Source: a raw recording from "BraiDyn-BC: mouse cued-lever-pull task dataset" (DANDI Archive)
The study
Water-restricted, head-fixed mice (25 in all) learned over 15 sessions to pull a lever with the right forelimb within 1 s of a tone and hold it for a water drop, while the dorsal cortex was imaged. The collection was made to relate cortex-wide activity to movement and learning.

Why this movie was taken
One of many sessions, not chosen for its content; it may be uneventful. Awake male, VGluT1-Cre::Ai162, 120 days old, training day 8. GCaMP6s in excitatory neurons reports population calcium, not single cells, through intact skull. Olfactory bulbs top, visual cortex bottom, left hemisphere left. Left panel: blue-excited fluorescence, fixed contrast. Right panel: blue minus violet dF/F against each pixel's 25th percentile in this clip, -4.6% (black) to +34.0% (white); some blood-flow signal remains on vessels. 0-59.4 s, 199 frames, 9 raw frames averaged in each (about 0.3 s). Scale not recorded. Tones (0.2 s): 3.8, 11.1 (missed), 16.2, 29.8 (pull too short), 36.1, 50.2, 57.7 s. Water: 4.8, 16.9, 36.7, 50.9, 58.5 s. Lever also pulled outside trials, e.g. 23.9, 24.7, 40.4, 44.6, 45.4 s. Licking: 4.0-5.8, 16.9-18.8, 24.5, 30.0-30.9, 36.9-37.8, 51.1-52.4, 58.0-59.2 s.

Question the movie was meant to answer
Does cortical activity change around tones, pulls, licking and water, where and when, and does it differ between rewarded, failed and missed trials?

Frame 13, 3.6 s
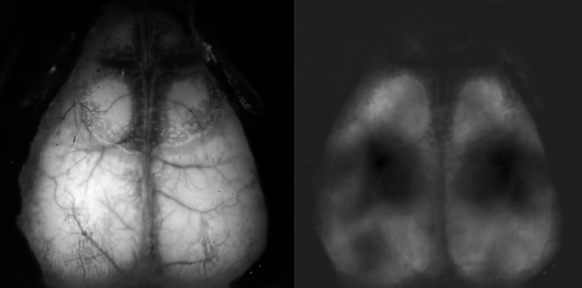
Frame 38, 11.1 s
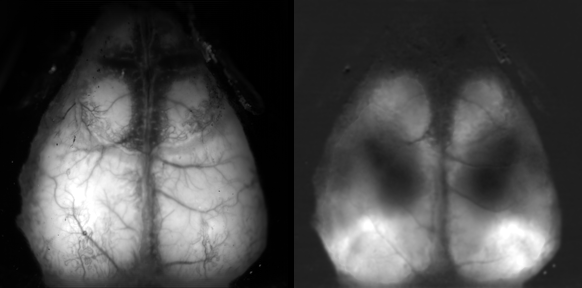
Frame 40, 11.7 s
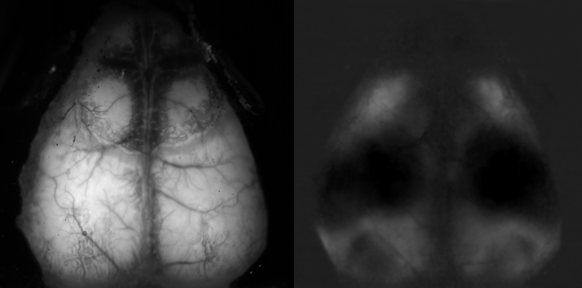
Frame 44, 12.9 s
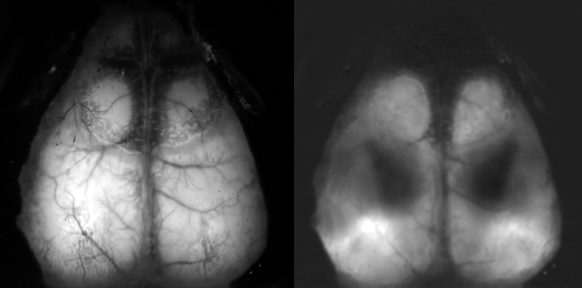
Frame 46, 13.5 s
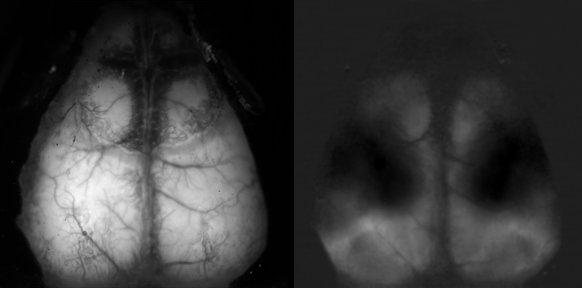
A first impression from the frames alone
The missed tone is the only one that landed on the peak of a cortex-wide burst, inside a burst train. Seen: bursts follow one another at 9.9, 11.1, 12.9 and 14.1 s, with a near-global low at 12.0 s, and the missed tone coincides with the 11.1 s peak (visual cortex above 30%). The answered tones at 3.8, 29.8 and 50.2 s came about 0.8-1.3 s after a burst peak, and those at 16.2, 36.1 and 57.7 s came with no burst. The earlier conclusion that pre-tone state did not predict outcome compared the patterns but not burst phase. Known: sensory detection in mice can depend on ongoing synchronous cortical state. Inference: a tone arriving at the burst peak, or inside a sustained train of low-arousal synchrony, may fail to recruit the movement network. One miss cannot establish this.

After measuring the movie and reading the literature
One missed tone fell on a cortical burst
The only tone this mouse ignored (1 of 7) sounded during a strong burst in its visual and frontal cortex, but one miss is about what chance allows, and 8 of 11 misses in another mouse came without strong activity.

The test that would decide the claim, hits against misses within one engaged animal by burst phase, cannot be run: this clip has one miss, and none of the five other movies holds both misses and rewarded tones.

What is seen is sound. When still, this mouse shows brief bilateral bursts, largest in visual cortex and extending to retrosplenial and frontal cortex, while the central limb zone stays low. The missed tone at 11.1 s coincides with a 28% peak. It is 1 of 1 missed and 0 of 6 pulled tones on a burst at thresholds from 10 to 20%. The burst began before the tone: the previous frame was 20%. Uncorrected blue fluorescence rises 22%, shifts are at most 0.25 px, and no frames repeat. Averaging nine raw frames blurs timing by up to 0.3 s but could not create it.

The contrast with answered tones is softer than first described. The rewarded 3.8 s tone came 0.2 s after an 18% frame. The rewarded 16.2 s tone followed three bursts in 5 s, the missed tone only one, which counts against the burst-train idea. The 12.0 s low covers just 55% of cortex pixels.

Whether burst phase matters is untested. Bursts fill 18.5% of the still time in which tones are given, because pulls delay tones. Matched to such moments, 76% of runs of seven tones would place at least one on a burst, and the missed one alone 5%. In the other mouse, largely disengaged, 3 of 11 misses fell on high activity against 2 expected (p=0.28); 8 did not. In favour, 0 of 20 rewarded tones in six movies were on a burst frame, and the pooled p is 0.007; but 11 of 12 misses come from one mouse, and one frame earlier p is 0.23. Stillness is not sufficient, since three equally still tones drew pulls. The quiet limb zone after the miss merely reflects the absent pull.

I favour chance timing, perhaps within a low-engagement spell (inference).

The source paper reports response rates and pull-aligned activity; the passages read contain no pre-cue hit/miss neural comparison. The idea is in print: Jacobs and colleagues found stronger global 3-6 Hz power before misses, and a preprint, abstract only, states that the phase of a spontaneous cortical mode at the cue predicts lever pulling in mice. What remains here is one illustrative trial.

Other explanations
1. Burst phase itself blocks the response (about 10%). For: 1 of 1 miss and 0 of 20 rewarded tones on a burst frame. Against: one within-animal miss; 8 of 11 misses elsewhere off-burst; 3.8 s rewarded 0.2 s after an 18% frame. That pull was the slowest (0.8 s, others 0.3-0.6 s), which is compatible with slowing but is one trial.

2. Membership of a burst train (about 7%). Tested by counting bursts in the 5 s before each tone: miss 1; rewarded 2, 3, 0, 1, 0; too short 2. This came out against it. Only if later bursts are counted (4 within +/-5 s) does the miss stand out, and these follow the missed pull.

3. Tone-evoked peak (about 3%). Against: rise already present in the previous frame; pulled tones evoke almost no visual rise within 0.3 s. It could add to frame 38.

4. Abnormal discharges of GCaMP mice (about 3%). For: large amplitude. Against: width 0.25-0.86 s at half height and the source paper reports none; but 0.3 s averaging and GCaMP6s decay broaden anything shorter, so untested here.

5. Motion, blood flow, averaging or display (<2%). Averaging nine raw frames can blur and shift a peak by up to 0.3 s but cannot create a 22% rise in uncorrected blue signal. The 25th-percentile baseline shifts levels, not order. The one-minute excerpt is why only one miss is available.

6. Absent limb activity after the miss (-2.8 to -4.5% against about +5 to +14% after pulled tones) only reflects the absent pull.

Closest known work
Nearest: PMC13738511 (bioRxiv; opened, abstract only) and its arXiv twin PMC13746218 (opened, abstract only). In mice, the phase of a spontaneous rotational mode, identified at rest, at a randomly timed cue predicts whether the lever is pulled. Same: spontaneous cortical phase at cue against lever response. Differs: a fitted rotational mode rather than visual burst peaks. That it uses this dataset is my inference.

PMC7758730 (Jacobs 2020; passages read): wide-field imaging; stronger global 3-6 Hz power before misses than choices in visual tasks; engagement-related desynchronisation in an auditory task too; baseline fluorescence slightly lower before choices. Differs: power over a pre-stimulus period, not 1-2 s bursts or tone phase.

PMC10241512 (passages read): facial movement and pupil predict not responding; cortical state predicts accuracy after errors. No burst phase.

PMC5604087 (abstract in search only): epileptiform events in GCaMP6 lines; bears on rival 4.

Left as new: only a single-trial example with slow visual-frontal bursts; no new rule.

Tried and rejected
Tone-evoked origin of the peak (rise in the previous frame). Motion, saturation, duplicate frames, subtraction artefact. Stillness alone as cause (three equally still tones drew pulls). Burst-train membership (the rewarded 16.2 s tone followed three bursts, the missed tone one). Pooled Fisher test as evidence (animals mixed; threshold and frame chosen afterwards). Limb-zone silence as evidence of failed recruitment (circular). Not possible here: 3-6 Hz power at 0.3 s per frame, pupil, within-mouse hit/miss statistics. ROIs were drawn by eye, not atlas-registered; the limb zone is approximate.

